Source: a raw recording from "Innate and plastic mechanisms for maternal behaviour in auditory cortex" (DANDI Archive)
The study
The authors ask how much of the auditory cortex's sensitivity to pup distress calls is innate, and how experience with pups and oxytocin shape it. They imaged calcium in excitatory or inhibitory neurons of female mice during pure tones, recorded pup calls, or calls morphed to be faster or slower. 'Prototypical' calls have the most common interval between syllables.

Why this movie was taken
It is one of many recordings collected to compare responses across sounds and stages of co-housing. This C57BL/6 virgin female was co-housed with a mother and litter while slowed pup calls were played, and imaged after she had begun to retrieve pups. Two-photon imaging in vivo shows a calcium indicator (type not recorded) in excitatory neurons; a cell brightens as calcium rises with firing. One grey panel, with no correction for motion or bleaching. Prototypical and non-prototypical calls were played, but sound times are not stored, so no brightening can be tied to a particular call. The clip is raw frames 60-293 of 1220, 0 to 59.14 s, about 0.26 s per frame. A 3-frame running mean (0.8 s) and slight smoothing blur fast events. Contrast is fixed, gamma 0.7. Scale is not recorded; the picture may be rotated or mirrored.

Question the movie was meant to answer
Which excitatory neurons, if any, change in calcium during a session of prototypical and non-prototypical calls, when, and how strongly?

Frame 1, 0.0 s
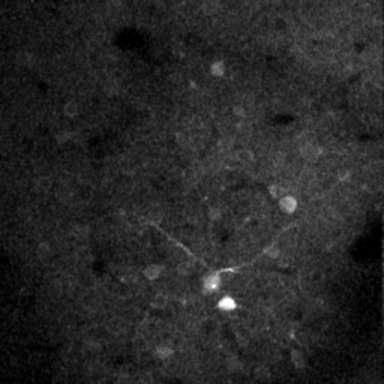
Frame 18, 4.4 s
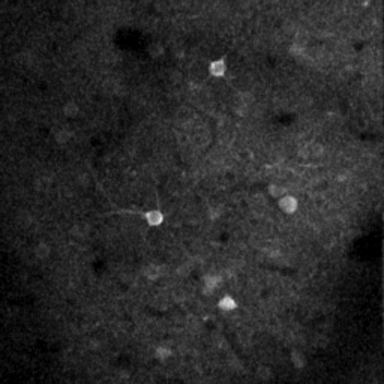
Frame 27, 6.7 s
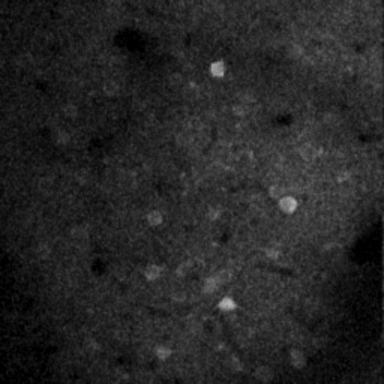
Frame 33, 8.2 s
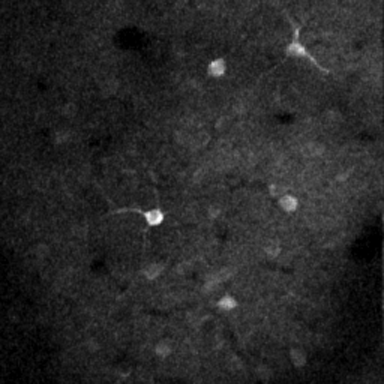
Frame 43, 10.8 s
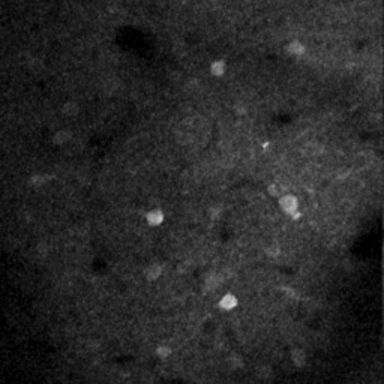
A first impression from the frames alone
A possible shared rhythm of about 11 s in the two cells, about 4 s out of phase. Frames: burst-neuron volleys start near 11.0, 22.4, 34.6, 44.4 and 55.6 s, so the gaps are roughly 10-12 s, and the cell is already decaying from an earlier event at 0 s. Compact-soma events start near 4, 26, 37.2, 48-50 and 58.2 s, close to multiples of 11 s with one skipped cycle near 15 s, when the ringed cell was active. The compact soma therefore tends to follow the burst neuron's main volley by about 3-5 s. Hazy-cell events at about 0, 13.5, 25, 35 and 45 s fall loosely in the same cycle. The notes treat these as separate handovers. Inference: a regular sound schedule, with cells preferring different parts or types of trial, could produce this; so could an infraslow arousal rhythm. Extra burst-neuron volleys at 13 and 50 s do not fit, the period was chosen after looking, and only about five cycles are available. If it holds, the lost sound times might be partly recoverable.

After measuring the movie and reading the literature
Apparent 11-second rhythm in two neurons does not repeat
In one 59-second clip two auditory-cortex neurons seem to flare about every 11 seconds, one after the other, but in two other recordings of the same mouse the same two neurons showed no detectable 11-second beat or order, so a chance pattern in irregular flares is the likeliest explanation.

Missing first: sound times, pupil or running data, the other 986 raw frames and the source paper's Methods were unavailable, so no cause could be tested directly.

Two neurons flare repeatedly: a burst neuron near the bottom and a compact soma near the top. The first reader saw flares near multiples of 11 s, the compact cell about 4 s behind.

The times are right: burst neuron 10.9, 22.4, 34.7, 44.4, 50.0, 55.7 s; compact soma 4.2, 26.2, 37.5, 48.3, 50.0, 58.2 s (frames). The beat depends on which are kept. The burst soma is clipped by the display, so I also read its dendrites. They add a volley at 13.2 s, and the set-aside one at 50.0 s is the second-largest, while the 'on-beat' ones at 22.4 and 34.7 s barely enter them. With all volleys the burst neuron is no more regular than random events (p 0.52 or 0.31). The compact soma is regular here (p 0.012), and the pair (p 0.008), but cells and clip were picked for looking regular. Four of six compact flares follow a burst by 2.5-5.5 s, p 0.095 with all volleys.

Two other recordings of mouse NV57 show both cells. With 11.1 s fixed, 0 of 4 cell-clips keep phase (p 0.22-0.42; joint 0.38), and 1 of 10 compact flares follows at that delay (chance 2.3). A rhythm with up to 1 s jitter would be missed in all four 0.4-4% of the time, and one with 1.5 s jitter 12-15%. Whole-field activity has no 10-11 s autocorrelation in 6 of 6 movies, a weak test.

Some measurements go the other way. In rec126 four cells together nearly fit 11.1 s (p 0.060), with a similar phase lag (3.8 s); rec123 fits neither (p 0.85; 9.9 s). The compact soma leads by 6-8 s in main and rec126, which equals lagging 3-5 s on such a cycle, but not in rec123, and over all lags it is p 0.25. Rec123 peaks at +5.1 s (p 0.070).

File lengths hint at 10.24 s trials if each call was repeated ten times, my assumption. Folding matches weakly within NV57 (p 0.015-0.048), but periods of 50-52 frames match as well and all six movies do not (p 0.17). This cannot recover the sound times.

I conclude that irregular bursts look periodic over a five-cycle excerpt (about 70%); the frame averaging cannot create 11 s spacing. Scheduled sound is the main rival (about 17%). The claim covers two cells in three clips of one mouse. Similar slow sequences are known in entorhinal cortex and were not seen in visual cortex (PMC10781645); nothing new is established here.

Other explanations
1. Fixed sound schedule, about 17%; not directly testable (no sound times; Methods unread). For: raw lengths 820, 1220, 1620 fit 20 + 400 x (2, 3, 4), and this session's name lists three calls; my inference is 400 frames per call, and ten repeats, which is assumed, would give 10.24 s trials. Folding on that clock gives a weak phase match over the three NV57 clips (p 0.015 block shuffle; 0.048 circular shift), and hazy onsets here fall 3.2-4.7 s into such trials (fixed 10.24 s, p 0.004 uncorrected). The compact soma also fits (p 0.038). Against: 50 and 52 frames do as well (p 0.022, 0.048), all six movies give p 0.17, and the burst, compact and hazy cells do not keep a phase in the other two clips. Burst onsets drift to 0.9, 2.2, 4.2, 3.7, 9.3, 4.8 s within the nominal trial.
2. Infraslow arousal rhythm, about 7%; no pupil or running data. For: the near-misses in rec126 (four cells p 0.060). Against: no whole-field autocorrelation in 6 of 6 movies (a weak test), and no repeat in the same two cells.
3. One cell handing over to the other, about 4%. For: 4 of 6 compact onsets follow at 2.5-5.5 s here, and rec123's +5.1 s peak (p 0.070). Against: 1 of 10 in the other clips, simultaneous onset at 50.0 s, opposite best lag here.
4. Motion, focus, bleaching or display, about 2%. Against: events fill dendrites and the round neuron varies only about 0.1 dF/F. The 3-frame mean blurs onsets by under 1 s and cannot create 11 s spacing; clipping hides volleys. The excerpt itself (five cycles) is what makes a chance pattern easy.

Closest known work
Nearest opened: PMC10781645 (passages), ultraslow periodic sequences in mouse entorhinal cortex, periods of tens of seconds to minutes, with similar sequences not observed in parasubiculum or visual cortex. Same: cells firing in a slow repeated order. Differs: hundreds of cells, no sound, another area. What is left as new here: nothing established.
PMC6968873 (opened, passages): correlated spontaneous two-photon activity in mouse auditory cortex; same area and method, no 11 s rhythm in the passages found.
PMC13251989, PMC10238096 (abstract openings only): arousal-linked cholinergic signals in cortex, relevant to rival 2.
PMC13326863 (abstract opening only): spontaneous and sound-evoked movements in auditory cortex; a possible cause of irregular bursts.
PMC8387235 (opened, passages), PMC13321355 (opened, passages): related maternal work; no two-photon trial timing found.

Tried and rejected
Somatic rise autocorrelation: burst peaks at 5.6 s (0.33) and 11.5 s (0.30), compact at 20.7 s (0.43) with weaker ones near 8-12 s; the other clips show peaks at other lags, including compact 9.7 s (0.14) in rec123 and hazy 9.7 s (0.12) and 19.5 s (0.34) in rec126.
Other periods in the held-out clips: rec126's pair was best at 15.6 s (p 0.023), unrelated to 11 s; rec123's at 6.6 s (p 0.80).
Whole-field power ranked highest at 84-98 frames, near the slow end of the range; the p 0.004 at 80 frames by block shuffle, which destroys slow structure, was treated as slow drift. At 38 frames the six movies gave p 0.018, one of 42 periods tried.
A 10.24 s trial clock was tried to recover sound times; too weak.
My first count of 0 compact flares after a burst in the held-out clips used somatic onsets only; adding dendritic volleys made it 1 of 10.
No repeated or spliced frames (minimum frame difference 3.86 grey levels).

